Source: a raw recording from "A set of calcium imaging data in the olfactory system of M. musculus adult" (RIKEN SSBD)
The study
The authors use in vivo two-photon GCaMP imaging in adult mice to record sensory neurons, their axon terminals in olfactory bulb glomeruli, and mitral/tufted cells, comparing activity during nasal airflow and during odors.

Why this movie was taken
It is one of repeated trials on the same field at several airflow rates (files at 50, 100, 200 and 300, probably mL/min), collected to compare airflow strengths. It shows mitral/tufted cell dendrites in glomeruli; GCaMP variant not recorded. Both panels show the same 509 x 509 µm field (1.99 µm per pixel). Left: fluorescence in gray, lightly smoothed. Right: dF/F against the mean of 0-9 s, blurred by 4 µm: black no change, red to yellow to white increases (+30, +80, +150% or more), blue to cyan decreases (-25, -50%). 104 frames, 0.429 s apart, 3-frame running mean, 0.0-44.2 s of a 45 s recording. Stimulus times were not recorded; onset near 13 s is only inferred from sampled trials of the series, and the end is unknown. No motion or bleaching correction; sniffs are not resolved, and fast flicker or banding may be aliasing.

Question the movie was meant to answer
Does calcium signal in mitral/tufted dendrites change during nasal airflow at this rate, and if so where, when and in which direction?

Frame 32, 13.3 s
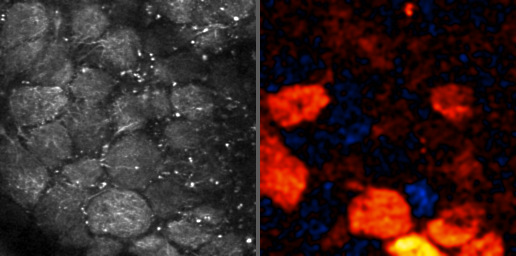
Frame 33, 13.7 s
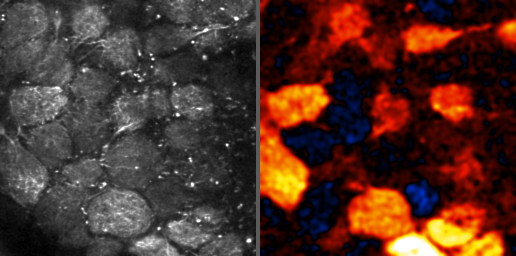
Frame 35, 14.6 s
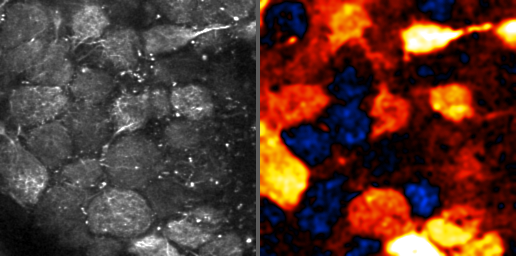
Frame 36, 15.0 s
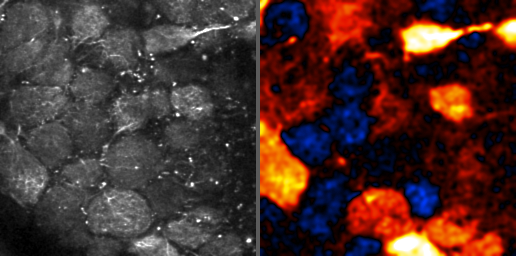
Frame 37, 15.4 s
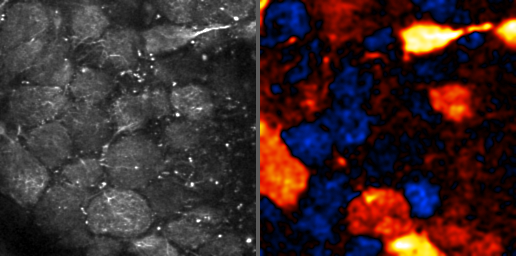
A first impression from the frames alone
Candidate pure OFF glomerulus. These tufts show no strong rise at airflow onset and no clear, persistent glomerulus-shaped decrease during it, then climb from about 23.6 s to near 40% by 27.5 s and decay by about 31.8 s. A tuft driven mainly when airflow ends is hard to explain as recovery from suppression. Its sensory axons may respond to reduced flow or pressure, or to odor returning in normal breathing; a floor effect hiding inhibition is also possible.

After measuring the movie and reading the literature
Olfactory spot that lights up after airflow
In one field of a mouse's smell center, one small spot of nerve-cell branches stays flat or dims slightly while air flows through the nose, then brightens about 10 s later, probably when the air stops, in all six recordings examined at four airflow strengths.

Mitral and tufted cells collect smell-channel input in glomeruli. In this field many glomeruli rise or fall when imposed nasal airflow starts, near 13 s. The first reader picked one that seemed to answer only when airflow ends.

Two tests the claim needs cannot be run: flow duration apparently never varies, and there is no flow, breathing or sensory-axon recording of this field. So 'OFF' rests on timing alone, and the cause is untested.

The event itself is real. In the main movie the spot is at -6% during 20-23 s, peaks at +70% at 26.6 s and is near baseline by 32-34 s. It sits mainly in a patch about 30 um wide at the western tip of a dim glomerulus; the rest rises about 27%. It repeats in 6 of 6 movies, +38 to +64%, at rates 50 to 300. It starts at 23.6-24.0 s, within a frame of the fall of a sustained ON glomerulus in 6 of 6, which makes a very delayed onset response unlikely but not excluded. It survives without motion correction, has no saturated pixels and is not matched in nearby tissue. Running-mean smoothing blurs timing by about one frame but cannot produce it.

The word 'pure' does not hold. The tip falls below sham windows during flow in 5 of 6 movies (one marginally; 4 of 6 by a stricter sham), averaging -7%. At onset it stays flat or dips while dark tissue beside it brightens by 12-22%, probably scattered light, so inhibition may be larger than measured (inference). The reader allowed for this hidden dip.

Is it recovery from suppression? Evidence is divided. Against: at rate 50 no dip is measurable yet the rise is full, and the tip has the second-largest rise of 85 non-ON tiles with only a small dip. For: across those tiles deeper dips go weakly with larger rises (Spearman -0.32), 28 of 29 suppressed tiles overshoot, and the whole field rises then. I therefore favor release from inhibition or rebound, unusually strong here (about 45%), over returning breathing or odor (25%) and a direct OFF drive from sensory axons (20%).

The probable source, Iwata et al. 2017, could not be opened and may plot these data. The nearest opened paper, PMC3578271, reports odor OFF responses in 2% of responding glomerular regions, with offset locking proven in cells. What remains new is one example under airflow in M/T dendrites. Another airflow paper was also unreadable. I score it a robust new case of a known kind. Varying flow duration, ramping flow down and imaging the same glomerulus's axons with nasal pressure would decide.

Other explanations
1) Returning breathing or odor, or a network-wide change when imposed flow ends: about 25%. For: whole field is 6-13 points above its pre-flow level in the OFF window. Against: the tip (23.6-24.0 s) leads the left half-field (24.0-24.9 s) in 5/6 and ties in 1; the state before 13 s shows no such level. Untestable without breathing data.
2) Sensory axons driven by falling flow or pressure (a direct OFF drive, the most novel reading): about 20%. For: little dependence on rate; full rise without dip at rate 50 (1 of 6 movies); earlier than suppressed glomerulus B (24.5-25.7 s) in 6/6. Against: dip in 5/6 movies; no axon data.
3) Very delayed ON response, about 11 s after onset: about 5%. Against: starts within one frame of the fall of the sustained ON glomerulus in 6/6, at rates 50-300. Not excluded, since duration is fixed.
4) Motion, focus, bleaching, display or neighbour bleed-through: under 3%. Against: checks. The upper ON neighbour changes by only -18 to +2 units while the tip gains 28-39; it has a small bump of its own near 26-28 s in some movies, which cannot supply the tip's rise.
Trial by trial, a larger dip goes with a smaller rise (r=+0.77, n=6), but shared baseline noise biases this, so it is not counted.

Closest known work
NEAREST OPENED: PMC3578271 (passages). Mouse juxtaglomerular neurons and glomerular regions have odor OFF responses; 2% of 91 responding glomerular regions were OFF; varied duration proved offset locking in cells. Same: glomerular-layer calcium rise at stimulus end. Differs: odor not airflow, synthetic dye in all cell types, not M/T dendrites. Left as new: one example with imposed airflow in M/T dendrites, with offset locking unproven.
PMC6397952 (passages): M/T cells selective for odor decrements. Differs: odor steps, constant total airflow.
PMC8127944 (passages): states that inhibition can induce excitatory rebound in tufted cells (cites Cavarretta 2018). Same: candidate mechanism. Differs: odor plumes.
PMC13116878 (passages): summarises Iwata 2017, airflow responses in about 50% of glomeruli (axons) and 80% (M/T dendrites). No OFF responses in passages read.
PMC12506969 (passages): airflow discrimination; no offset responses in passages read.
PMC3027679 (passages): rat M/T units under imposed nasal flow; no offset response in passages read.
PMC8059884 (passages): glutamate input dynamics to M/T dendrites; no OFF result in passages read.
PMC6596515 (Wu 2017, airflow patterns in the bulb): could not be opened.

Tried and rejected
Motion, motion-correction artefact, saturation, gamma inversion, neighbour bleed-through: rejected. The 3-frame running mean blurs timing by about one frame either way but cannot create a rise lasting 5-7 s; the tip ROI was chosen on main-movie frame 65, so that amplitude is selected, but the other five movies are independent. Pooling does not create the rise (seen in each movie), though the mean dip p-values do rest on pooling n=6. Fluorescence floor: raw 48-63 of 255, not at floor, but unsubtracted offset and scattered light can shrink a dip.
Withdrawn after the final check: 'depth of suppression does not predict the rise' and 'a more suppressed neighbour only returns to baseline' as general arguments. The latter holds for supp A in 4 of 6 movies, while supp B overshoots in 6 of 6.
A second OFF-like patch at the bottom edge (+36 to +67%, flow mean -10%; crossing at 23.6-24.0 s) is cut by the border and also dips in all 6.
First call of the trace table stopped with an error; redone in a check.

